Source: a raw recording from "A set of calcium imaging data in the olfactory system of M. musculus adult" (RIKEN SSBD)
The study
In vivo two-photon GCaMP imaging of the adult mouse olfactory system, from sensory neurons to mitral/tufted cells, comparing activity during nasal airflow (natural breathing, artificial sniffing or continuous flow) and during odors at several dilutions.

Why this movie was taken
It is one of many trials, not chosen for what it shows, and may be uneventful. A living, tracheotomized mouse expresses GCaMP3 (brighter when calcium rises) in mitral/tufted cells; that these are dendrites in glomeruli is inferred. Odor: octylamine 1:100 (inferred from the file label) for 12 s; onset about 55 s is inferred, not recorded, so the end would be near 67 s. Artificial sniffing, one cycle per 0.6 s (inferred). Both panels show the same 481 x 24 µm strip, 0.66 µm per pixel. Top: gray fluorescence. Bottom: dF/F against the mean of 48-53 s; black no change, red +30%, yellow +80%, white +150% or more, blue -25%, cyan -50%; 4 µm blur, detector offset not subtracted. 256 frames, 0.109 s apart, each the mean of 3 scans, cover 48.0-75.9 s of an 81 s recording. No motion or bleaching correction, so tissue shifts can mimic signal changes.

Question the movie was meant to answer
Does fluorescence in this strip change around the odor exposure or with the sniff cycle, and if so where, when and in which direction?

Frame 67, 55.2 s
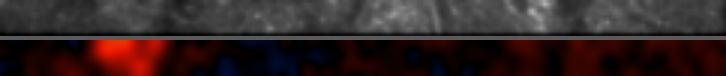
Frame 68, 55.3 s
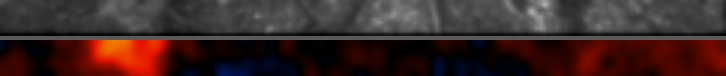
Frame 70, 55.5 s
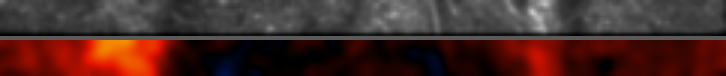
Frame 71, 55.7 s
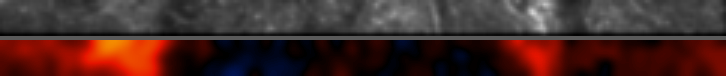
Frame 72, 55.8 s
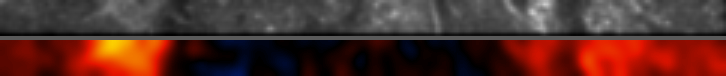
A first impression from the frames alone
The earliest glomerulus is not the last to stop, so response order does not match one ranking of odor sensitivity. Seen: the first glomerulus starts at 55.1-55.2 s, before the others, yet fades during the odor and is at baseline by 67.8-68.0 s. Its outermost neighbours start later, build until about 58.5 s and are still driven at 73-75 s. The far-end tufts are strongest but stop sharply. Established: under simple receptor binding, the most sensitive glomerulus should respond first and lose its response last as odor dilutes. Inference: if residual octylamine drives the late pulses, the first glomerulus should still respond unless it has adapted or been inhibited. Otherwise the late pulses come from something other than residual ligand, or odor reaches different parts of the epithelium on different schedules.

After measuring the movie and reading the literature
First glomerulus to respond stops before later ones
In four of four repeat trials in one mouse smelling octylamine, the glomerulus that responded most strongly at the first sniff faded during the odor and fell silent when it ended, while its slower neighbor kept pulsing with each artificial sniff until the movie ended about eight seconds later.

What cannot be settled comes first. No movie offers another dilution, blank air or a second pulse, so glomerular sensitivity, adaptation and odor clearance are untested. Everything below is one field, four repeat trials.

The description holds in 4 of 4. During the inferred octylamine exposure, the glomerulus near the left end (G1) gives the largest first-sniff response (65-83%). In the main movie it peaks at 56 s, falls to 21% by 65-67 s and is at baseline from 67.8 s. Its outer neighbor (G0) starts smaller, builds to +175% near 59 s, and remains about 50% up at 68.5-71 s and 21% at 73-76 s. The far end (FE) is strongest and collapses at offset. The onset lag of G0 is small: 0.01-0.20 s at half-rise, unresolved in one trial. "Later" therefore means within the same sniff.

After offset, G0 and the band T2 pulse every 0.61 s with amplitudes near 13 and 9 points, while G1 and FE are at or near noise. Before odor G0 pulses at only about 1 point. During odor, G1 and FE peak early in each sniff and G0 and T2 0.13-0.17 s after FE, in all trials and with three detrending methods. Both late-phase regions persist and both early ones stop. A fifth, the tuft T1, breaks a strict rule: fairly early phase, yet sustained. Averaging, smoothing, drift or clipping do not produce this, but the excerpt hides when the pulses end.

Interpretation is only partly supported. The reader excepted adaptation or inhibition of G1, and that exception is live: G1 fades in 4 of 4, and published habituation, attributed to sensory neurons, recovers over minutes (PMC4585128). Yet in 2 of 4 trials G1 burst to 46% and 64% about a second before offset, so it was not fully unresponsive there. My inferred account is a slowly arriving, slowly clearing drive to G0 and T2, and a fast drive plus adaptation or inhibition in G1. G0's sniff timing is steady across offset, which fits. Against it, G0 declines during odor, and T2 shifts phase and rises after offset in two trials, so release from inhibition remains possible, especially for T2 and T1.

The nearest paper opened, PMC8059884, already documents diverse onset, adaptation and slow return among glomeruli given one odor. What is left is the association of sniff phase with persistence, in four of five structures. The source paper was not found, and papers on odor afterimages and latency were closed to me. I rate this a repeatable new case of a known kind.

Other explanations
1. Slow deactivation or slowly unbinding high-affinity receptors in G0/T2, without regional odor delay (about 20%). For: FE falls from its last peak (171-178%) to 9-16% within 1.9 s, so persistence is not indicator decay. Against: slow build and late phase need a further assumption. Not separable here.

2. Bulbar after-activity or release from inhibition when FE stops (about 20%; likelier for T1, possible for T2). For: after one weak sniff at 67.7-67.8 s, G0's per-sniff mean recovers by about 10-21 points in the trials whose printout was complete (15, 14, 13; trial 12 was cut off, its G0 row shows 48 to 58). T1 rises after offset; T2 shifts phase. Against for G0: timing unchanged and smooth decline afterward.

3. G1 is insensitive and merely gets odor early (about 15%, overlaps the best explanation). For: prompt stop, earliest sniff phase. Against: largest first-sniff response, 4/4. Needs dilutions.

4. Airflow response only (under 10%). Against: pre-odor sniff amplitude 0.7-1.6 versus about 12.7. A blank trial is missing.

5. Motion, bleaching, scatter, indicator kinetics or excerpting (under 3%); see tried_and_rejected.

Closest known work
NEAREST: PMC8059884 (opened at passages). Same: glomeruli given one odorant differ in onset latency; some adapt, some build slowly, some return slowly after offset; patterns repeat across presentations and change with concentration; mitral/tufted calcium follows glutamate input. Different: shorter odors (2-4 s); passages read do not rank onset against offset, link sniff phase to persistence, or show sniff-locked pulses 8 s after offset. LEFT AS NEW: only that link, in one field.

PMC4585128 (opened): glomerular habituation to a 30 s odor, attributed to sensory neurons, recovering over minutes. No onset/offset order.
PMC11908152 (opened at passages): more sensitive glomeruli can respond less at high concentration; amplitude, not duration.
PMC6768483 (opened at passages): activation unfolds over about 200 ms after inhalation; no after-odor ranking in passages read.
PMC9352350 (opened at passages): amine-sensitive glomeruli; nothing on octylamine in the returned passages.
PMC3610170 (opened at passages): apparent offset responses caused by sniff bursts in awake mice; sniffing here is artificial (inferred) and steady.
PMC3761593, PMC6674558, PMC6666444 (odor afterimage, latency patterns, peripheral adaptation): tried, not in the open collection; known only from titles and citations.

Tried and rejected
PROCESSING AS A CAUSE
- Averaging 3 scans (0.109 s): limits onset order, and trial 14's 0.01 s half-rise lead is unresolved. Phase lags of 0.13-0.17 s come from fits over about 15 sniffs and change by 0.01 s at most with three detrending methods.
- Gray smoothing mixes edges only: G1 and G0 switch over near column 95.
- Excerpt: ends at 75.9 s of 81 s, so when the pulses stop is unknown. Stimulus times are inferred; comparisons between regions do not depend on them.
- Offset not subtracted: changes percentages, not order or timing.
- Drift under 1 enlarged pixel; clipping under 0.5% of pixels and no repeated frames. Bleaching cannot make sniff-locked pulses.

OTHER CHECKS
- Hidden late pulses in G1: none above noise at sniff frequency or in subregions, means -4 to +4% (trial 12's subregion rows were cut off); the same test finds 12.7 points in adjacent G0.
- Simple 4 SD onset for T1 and FE: tripped by pre-odor noise (54.89 s trial 14, 54.02 s trial 12), not used.
- Late G1 bursts as shared delivery changes: correlations weak and inconsistent (-0.55 to 0.47).
- Dose-response, blank and probe pulse: cannot be run.

MEASUREMENTS AGAINST MY READING: T1 persists despite early phase; T2's phase shifts across offset and it rises in 2 trials; G0 declines during odor; late G1 bursts in 2 of 4 trials; near-zero onset lead in trial 14. At 58-62 s G0's phase also differs by about 13-20 degrees from 62-67 s.

